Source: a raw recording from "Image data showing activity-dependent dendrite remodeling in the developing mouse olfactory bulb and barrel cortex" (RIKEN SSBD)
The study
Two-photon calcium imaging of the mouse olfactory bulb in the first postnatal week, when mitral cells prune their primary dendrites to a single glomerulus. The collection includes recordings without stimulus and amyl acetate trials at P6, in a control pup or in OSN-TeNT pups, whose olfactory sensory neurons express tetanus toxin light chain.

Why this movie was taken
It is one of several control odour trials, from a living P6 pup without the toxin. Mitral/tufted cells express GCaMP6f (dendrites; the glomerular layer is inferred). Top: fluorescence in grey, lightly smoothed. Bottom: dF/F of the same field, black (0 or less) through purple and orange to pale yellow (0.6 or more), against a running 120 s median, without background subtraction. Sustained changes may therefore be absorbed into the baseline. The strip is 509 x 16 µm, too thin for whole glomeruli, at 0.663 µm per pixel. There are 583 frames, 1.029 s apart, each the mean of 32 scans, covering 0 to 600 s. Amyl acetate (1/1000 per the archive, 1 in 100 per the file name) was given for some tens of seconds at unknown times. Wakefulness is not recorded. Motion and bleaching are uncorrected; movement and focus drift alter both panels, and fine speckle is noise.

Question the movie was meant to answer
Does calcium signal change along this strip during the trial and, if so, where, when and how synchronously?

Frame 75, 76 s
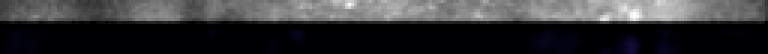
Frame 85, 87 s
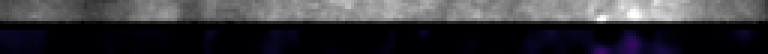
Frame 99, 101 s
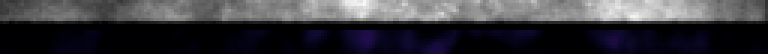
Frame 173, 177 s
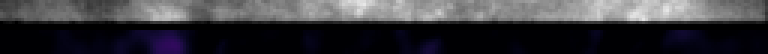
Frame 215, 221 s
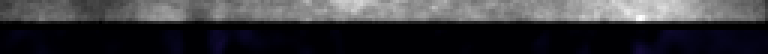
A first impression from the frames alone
Weak smooth rises every 120 s in a hot spot that travels with the tissue. GCaMP6f rises weakly for 6-9 s at about 32, 152, 273, 393 and 514 s. In the sheets the hot spot keeps nearly the same distance from the gap border at 34, 154, 274 and 394 s, although the tissue at 394 s has shifted several micrometres the other way. A spot that moves with its landmarks is hard to produce by displacement against a fixed baseline. The regular interval suggests repeated amyl acetate reaching a weakly responsive glomerulus, since spontaneous bursts are irregular. Odour times are not recorded, so the cause is inferred.

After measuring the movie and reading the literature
Newborn mouse smell circuit brightens every 120 seconds
In a six-day-old mouse, a small patch of smell-processing dendrites brightened five times at 120-second intervals, each within two seconds of a much stronger response in another recording from the same pup, so a regularly delivered stimulus, probably the odour, is the likely cause.

Missing first: no valve log, blank trial or toxin-silenced pup could be examined, so the pixels establish a timed response, not that odour caused it.

In the main movie a patch of mitral/tufted dendrites, across a dark gap from a bursting group, brightens 5 of 5 times at two-minute intervals: 32, 152, 272, 393 and 514 s, by 25-51% for 4-8 s. Compared with other frames matched for tissue position and focus, all five rises (24-45%) exceed the 99th percentile of 226 non-event windows, and four exceed the maximum. Regressing out shift, far-field motion and the neighbour leaves the rise. The 120 s running median did not make it: registered fluorescence against the previous ten seconds shows it. Its position stays within 4 µm in the tissue frame, but only the 393 s event was substantially displaced (by 8-12 µm), so that part of the first reader's argument rests on one event.

That event is also the weakest: a neighbour burst raised its baseline, the tissue shifted 7 µm during it, and it fails a held-out test (P=0.08) that the other four pass.

The strongest evidence is another recording of the same pup. Image0007 brightens strongly 5 of 5 times, at 31.0, 151.1, 271.6, 391.8 and 512.0 s, and the weak patch follows by 0.9-1.9 s. Imposing those times on the main movie selects 153-183 µm and no other position. Shared period and phase in two files imply a clock started with each recording. In the other two of three movies opened, weak candidates did not survive held-out testing.

The best explanation is scheduled stimulation, most likely the amyl acetate mentioned but not timed in the record. Airflow, pressure or arousal at valve opening remains possible. That the patch is one weakly responsive glomerulus is inferred; the strip is too thin to show it.

The neighbour bursts irregularly, and its locking is mostly non-significant, yet it sits above matched frames at 5 of 5 events. I therefore do not claim that it ignores the stimulus. Light from it adds something to the patch, but too little to account for the rises.

Odour-evoked bulb activity in pups is known: octanal drives it at P8-10 (PMC6354964). The probable source paper, Fujimoto et al. 2023, was unreadable. What is left is practical: stimulus responses starting near 31, 151, 271, 392 and 512 s in two files, which helps separate evoked from spontaneous activity.

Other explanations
1. Airflow, valve pressure or arousal at stimulus onset rather than odour (about 10%): same timing predicted; restriction to one patch in the main movie counts somewhat against a global state change. Not excluded.
2. Lateral or focal motion as the whole cause (about 2%): against, per-event shifts -2.1, +1.6, -5.0, +7.3, +2.0 µm and matched frames. It may contribute at 393 s.
3. Spontaneous 120 s rhythm (about 2%): against, same phase in a separate file.
4. Light from the bursting neighbour (about 1% as the full cause): it does contribute (r=0.77, slope 0.18 between stimuli), and the neighbour is itself higher than in matched frames at 5 of 5 events (+0.04 to +0.43). Slope times neighbour gives at most about 0.08, against patch rises of 0.24-0.45.
5. The 120 s running median (below 1%): local 10 s baselines and matched frames of registered fluorescence, without that median, show the rises.

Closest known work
PMC6354964 (opened), nearest result: octanal evokes olfactory bulb activity in P8-10 mouse pups. Same: functional neonatal odour responses. Different: electrophysiology, anaesthesia, other odour, older pups.
PMC11873734 (opened), nearest system: in vivo GCaMP6f in neonatal mitral cells with glomerulus-specific spontaneous activity from P3; no odour response in the passages read.
PMC5613225 (opened): mitral cell GCaMP6s responses including isoamyl acetate, in adults.
PMC10644373 (opened) and PMC5943276 (opened): neonatal dendrite development, no odour imaging in the passages found.
PMC4585128 (not opened; abstract): glomerular habituation.
Left as new: only the recovered stimulus timing for two files, and one weak P6 calcium example.

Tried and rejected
Claim that the neighbour is independent of the stimulus: dropped. Stimulus-locked tissue shift: mean 0.77, 1.7, 1.62, -0.69 µm in the four movies, null SD 1.4-1.77, none beyond about 1.2 SD, though all five are positive in Image0007. Image0008 110-160 µm: P=0.12. Image0008/0009 candidates near 375-385 µm: pooled P below 0.006 in regions picked after looking, not upheld by leave-one-out. Same field as Image0007: best profile correlation 0.79 at 94 µm offset over a broad search, inconclusive. Steady habituation: no monotonic decline in five amplitudes. In Image0007 about 10% of pixels in a region sampled around one event are saturated, so its peak is a lower bound.

